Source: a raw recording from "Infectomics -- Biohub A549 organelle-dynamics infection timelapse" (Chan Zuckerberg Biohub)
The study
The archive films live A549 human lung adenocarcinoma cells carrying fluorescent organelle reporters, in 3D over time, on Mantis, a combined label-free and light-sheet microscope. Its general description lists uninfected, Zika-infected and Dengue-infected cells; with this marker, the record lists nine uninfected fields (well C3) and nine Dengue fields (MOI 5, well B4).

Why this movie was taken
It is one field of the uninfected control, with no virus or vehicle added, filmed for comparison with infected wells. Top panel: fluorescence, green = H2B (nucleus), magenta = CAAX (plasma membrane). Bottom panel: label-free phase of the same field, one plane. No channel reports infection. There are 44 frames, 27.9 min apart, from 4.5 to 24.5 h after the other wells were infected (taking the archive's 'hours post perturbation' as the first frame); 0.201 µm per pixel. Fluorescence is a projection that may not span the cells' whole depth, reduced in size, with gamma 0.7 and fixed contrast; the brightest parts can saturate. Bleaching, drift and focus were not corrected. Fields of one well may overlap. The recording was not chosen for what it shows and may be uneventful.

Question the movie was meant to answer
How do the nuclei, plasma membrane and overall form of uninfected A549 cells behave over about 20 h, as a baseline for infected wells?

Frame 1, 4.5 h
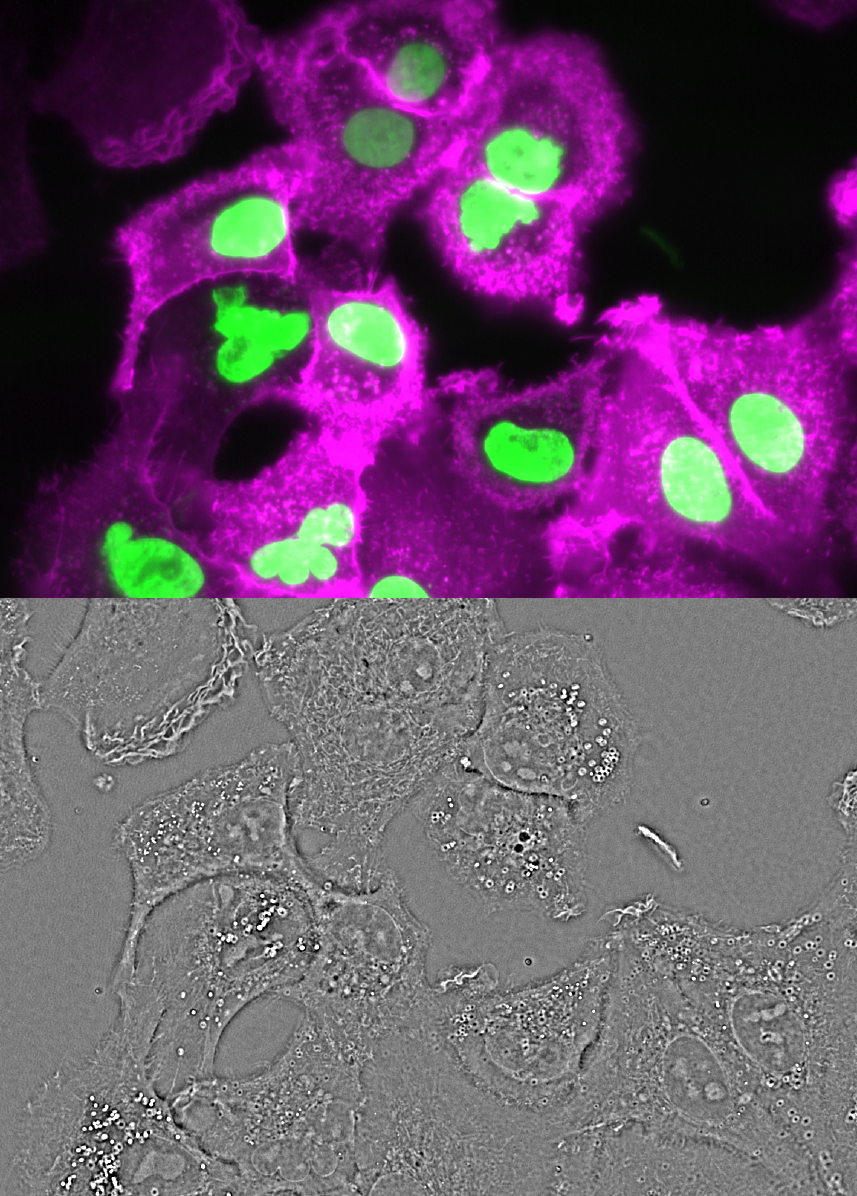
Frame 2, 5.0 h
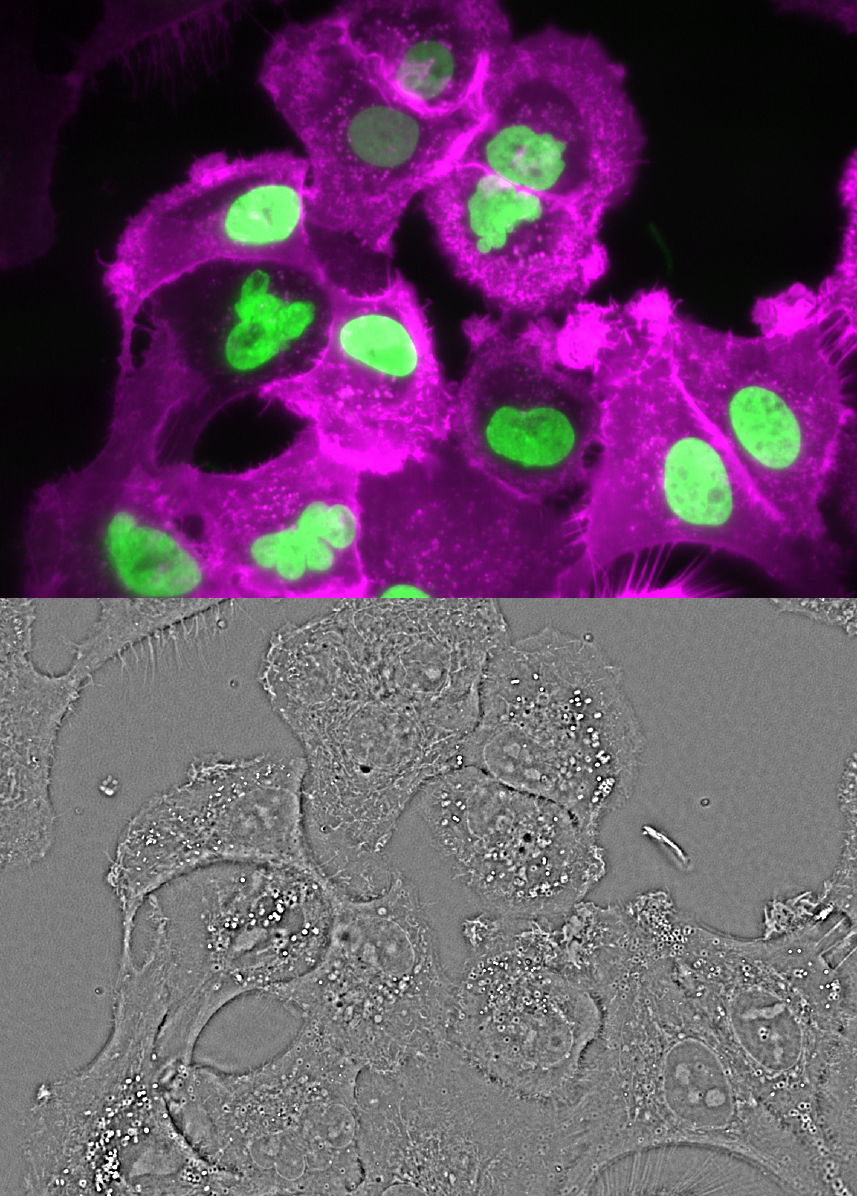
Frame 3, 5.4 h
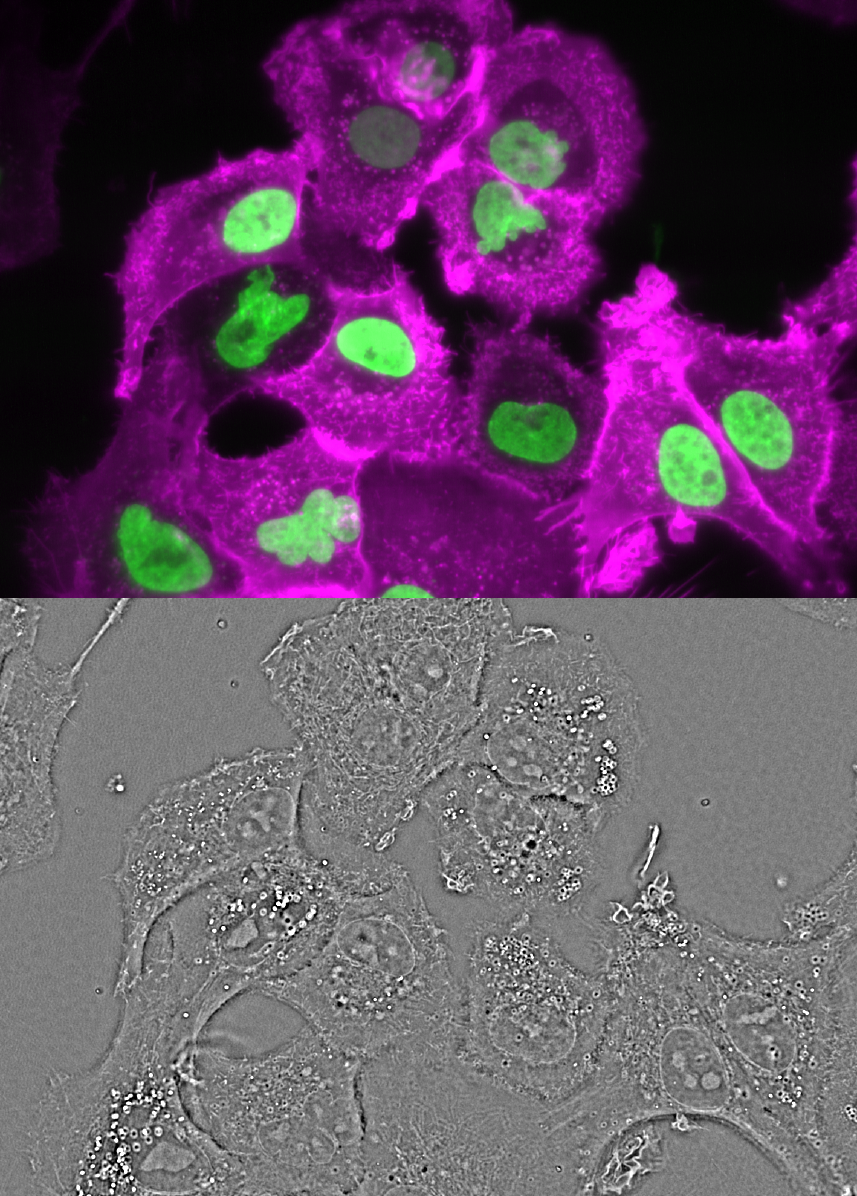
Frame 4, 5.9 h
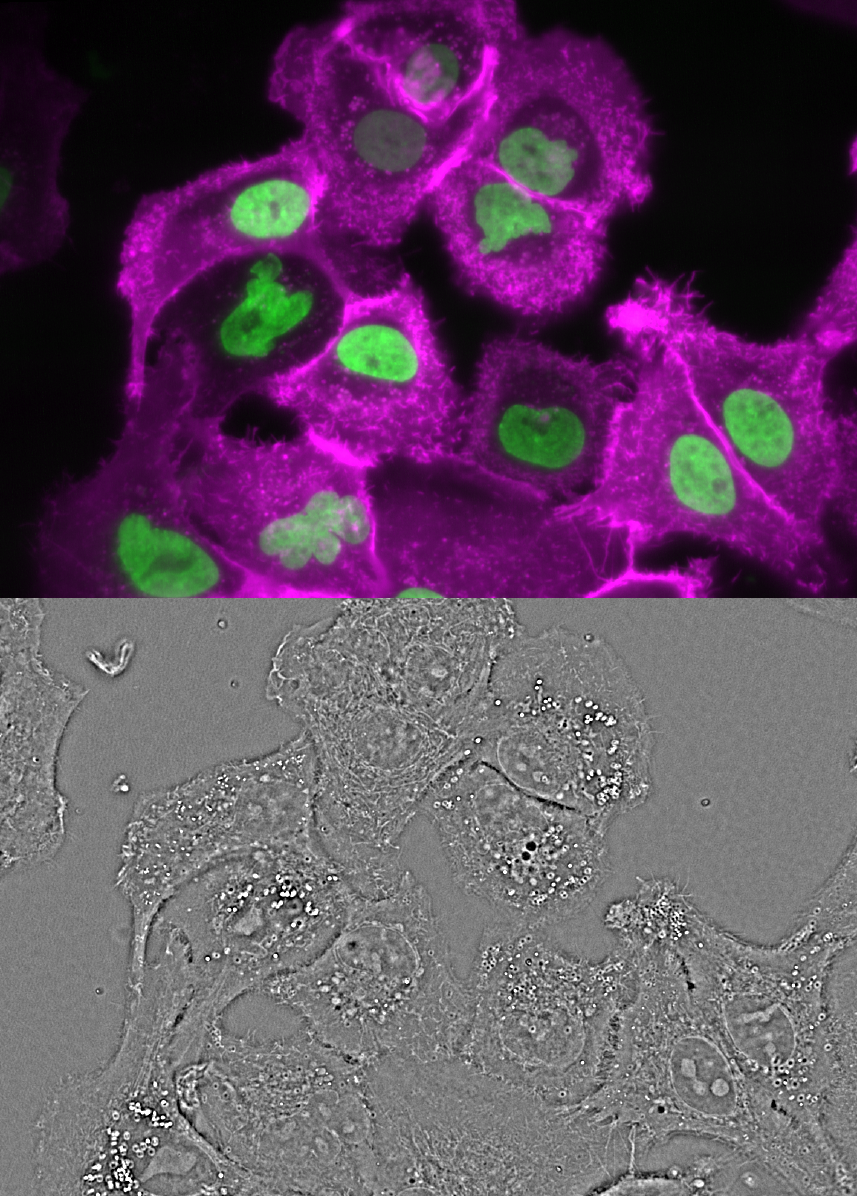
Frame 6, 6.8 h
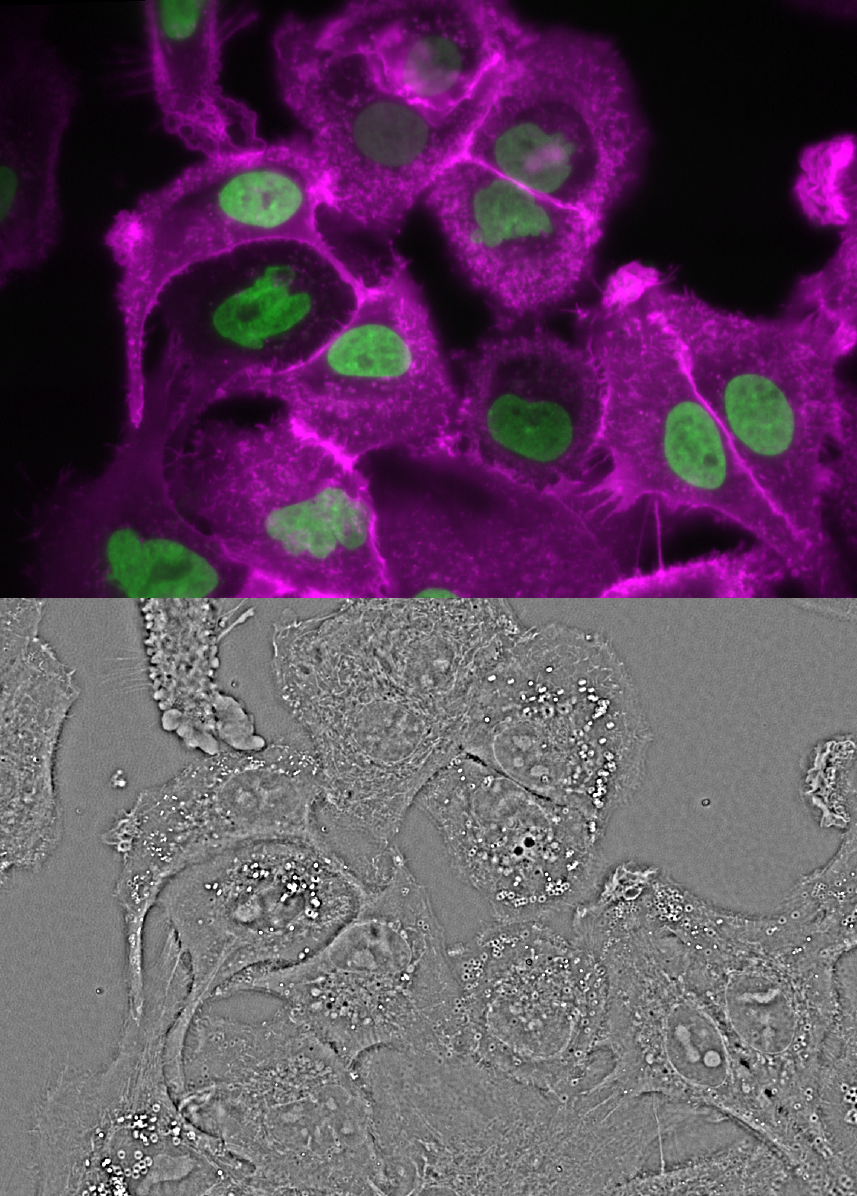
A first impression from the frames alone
A CAAX compartment forms beside or around older phase-dark inclusions, becomes a ring, then fades: a roughly 16 h life history. Seen: phase shows dark inclusions near this nucleus from the first frames, before any compact CAAX spot. Diffuse CAAX gathers there at about 7.8 h, is compact by 8.7-9.2 h, elongated at 11.5-12.4 h, ring-like at 15.2-15.7 h, then small and weak by 23.6 h and not evident at 24.5 h, while dark inclusions remain. The partner above shows a similar patch at 6.8-8.2 h that does not persist. Inference: the inclusion may precede its CAAX-rich membrane, as expected if endolysosomal or autophagic membrane gathers around stored material, rather than a Golgi simply being visible. Co-location in projection does not prove wrapping, and a focus shift could have exposed an existing compartment.

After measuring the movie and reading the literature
Bright membrane cluster seen before its dark body
In one uninfected lung cancer cell, a cluster of marked membrane sat beside the nucleus for about six hours before a 3-micrometre dark body became visible at the same place, and the cluster then faded; whether the dark body formed there or only moved into view is untested.

First, what is missing. This is one event in one cell. The tests that would decide it, z-registration of CAAX with phase and organelle markers, cannot be run on these movies: the fluorescence is a projection that may not span the cell, and the phase is one plane. Either could create apparent co-location, or apparent appearance and loss.

What is seen is this. In an uninfected A549 cell with a lobed nucleus, the CAAX reporter, meant for the plasma membrane, also marks a compartment in the nuclear hollow. It emerges as a mottled patch at 7.8 h, compacts, stretches at 11.5-13.3 h, is rounder at 14.3-15.7 h and is nearly gone by 23.6 h. Its late decline exceeds that of the cell's own membrane signal. A rim brighter than the centre was measured in only 2 of 35 frames.

The first reader proposed membrane gathering around older dark inclusions. That is not supported. In all 13 frames from 7.8 to 13.3 h the phase image beneath the CAAX body is no darker than control positions, while the older dark bodies lie 4-8 µm away with nearly flat CAAX profiles, bar weak early exceptions. A dark body is under the CAAX in all 19 frames from 14.7 to 23.1 h, beyond all 300 control positions in 15 of them.

Did the dark body form there, or come into view? A check run for this revision found the dark fraction elsewhere in the cell level across the transition (0.059, 0.064, 0.061) while the target rose from 0.07 to 0.34. That disfavours a cell-wide plane shift. Against this, large dark blobs elsewhere in the cell increased at 14.7-15.7 h and dark bodies across the field increased later, and the optical section changes around the patch's first appearance. A local depth change therefore stays a serious rival, about 35%.

My preferred account, about 50%, is a Golgi or recycling-type compartment, where CAAX proteins are expected (PMC7893820), in which a vacuole-like body enlarged or to which it docked. Identity and mechanism are inferred. Fluid content is suggested by the contrast of nucleoli and of CAAX-excluding spheres in another field, but bright specks within the target in several frames speak against plain fluid.

CAAX patches without dark bodies occur in other cells, so the patch itself is ordinary. A CAAX-coated dark body was found in 0 of 5 other movies, by a detector that scored the known case above threshold in 8 of 19 frames. The nearest paper opened, PMC11599563, describes low-protein vacuoles forming over hours after hypotonic treatment; only the order seen in this untreated cell would be new. The record reports none of it.

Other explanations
1. Depth or focus change brings an existing CAAX-coated body into the phase plane, and a similar change exposes the patch at frame 8 and hides it at 42-44: about 35%. For: surface texture gives way to clear interior section as the patch appears; more dark blobs later. Against: dark fraction elsewhere in the cell is level across frames 15-28. Local vertical movement cannot be excluded.
2. Endolysosomal/autophagic membrane gathering on older stored material (first reader): about 5%. The visible older bodies are elsewhere with nearly flat CAAX. An older body below the phase plane at the same site would still fit, but was not seen.
3. Lamellar body or other lysosome-related organelle: about 5%. Size overlaps (0.1-4.5 µm, PMC7846596) and the bright contents would fit; a lipid-rich body should be mainly bright in this contrast (established knowledge), but this one is mainly dark.
4. Macropinosome or surface-derived vacuole: about 5%. CAAX would be expected; no inward travel was seen at 28-min sampling, which is too slow to exclude it.
5. Chance overlap or panel misregistration: unlikely. Holes in C_3_000002 align within about 3 px, 0.6 µm, and co-position lasts about 9 h; overlap at different depths is part of rival 1.

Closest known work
Nearest opened: PMC11599563 (passages; abstract), vacuoles in hypotonically treated mammalian cells, mostly LAMP-1 positive, LC3 negative, low protein by TIE phase imaging. Same: vacuoles developing over hours. Differs: induced by treatment, numerous, no CAAX cluster described in the passages read. What would be left as new is only the order, CAAX cluster before dark body, in one untreated cell.
PMC9267113 (opened): macropinosome-derived vacuoles in A549 given Jaspine B. Same line; differs: drug-induced, cytotoxic, no CAAX marker in the passages read.
PMC7893820 (opened): CaaX processing at the ER and NRAS flux through the Golgi. Makes a juxtanuclear CAAX signal ordinary; no vacuole.
PMC7846596 (opened): ABCA3-coated lamellar-body-like organelles in A549; overlapping size, other marker.
PMC2726762 (abstract only): Rab21 transiently on macropinosomes, with Rab recruitment lagging by about a minute; here, hours.
PMC7793866 (abstract only): farnesylated PRL-1 at plasma membrane, early and recycling endosomes.

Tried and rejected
Bleaching as the cause of the fade: the spot fell more than the cell's membrane signal, clearly only from frame 37. Cell-wide focus jump at frames 21-22: no step in texture or in dark fraction outside the target; but dark-blob area outside the target did rise at 23-25, so depth is not rejected. Misregistration: holes align within about 3 px. CAAX coats on dark bodies in general: none in five other movies, with partial detector sensitivity. A stricter detector flagged nothing in the main movie, failing its positive control, so its negatives were not used. Tracker positions at frames 6-7 and 43-44 were on other structures and not used. A similar sequence in the post-mitotic cell (frames 30-44) was inconclusive: its CAAX spots overlap only small dark marks.

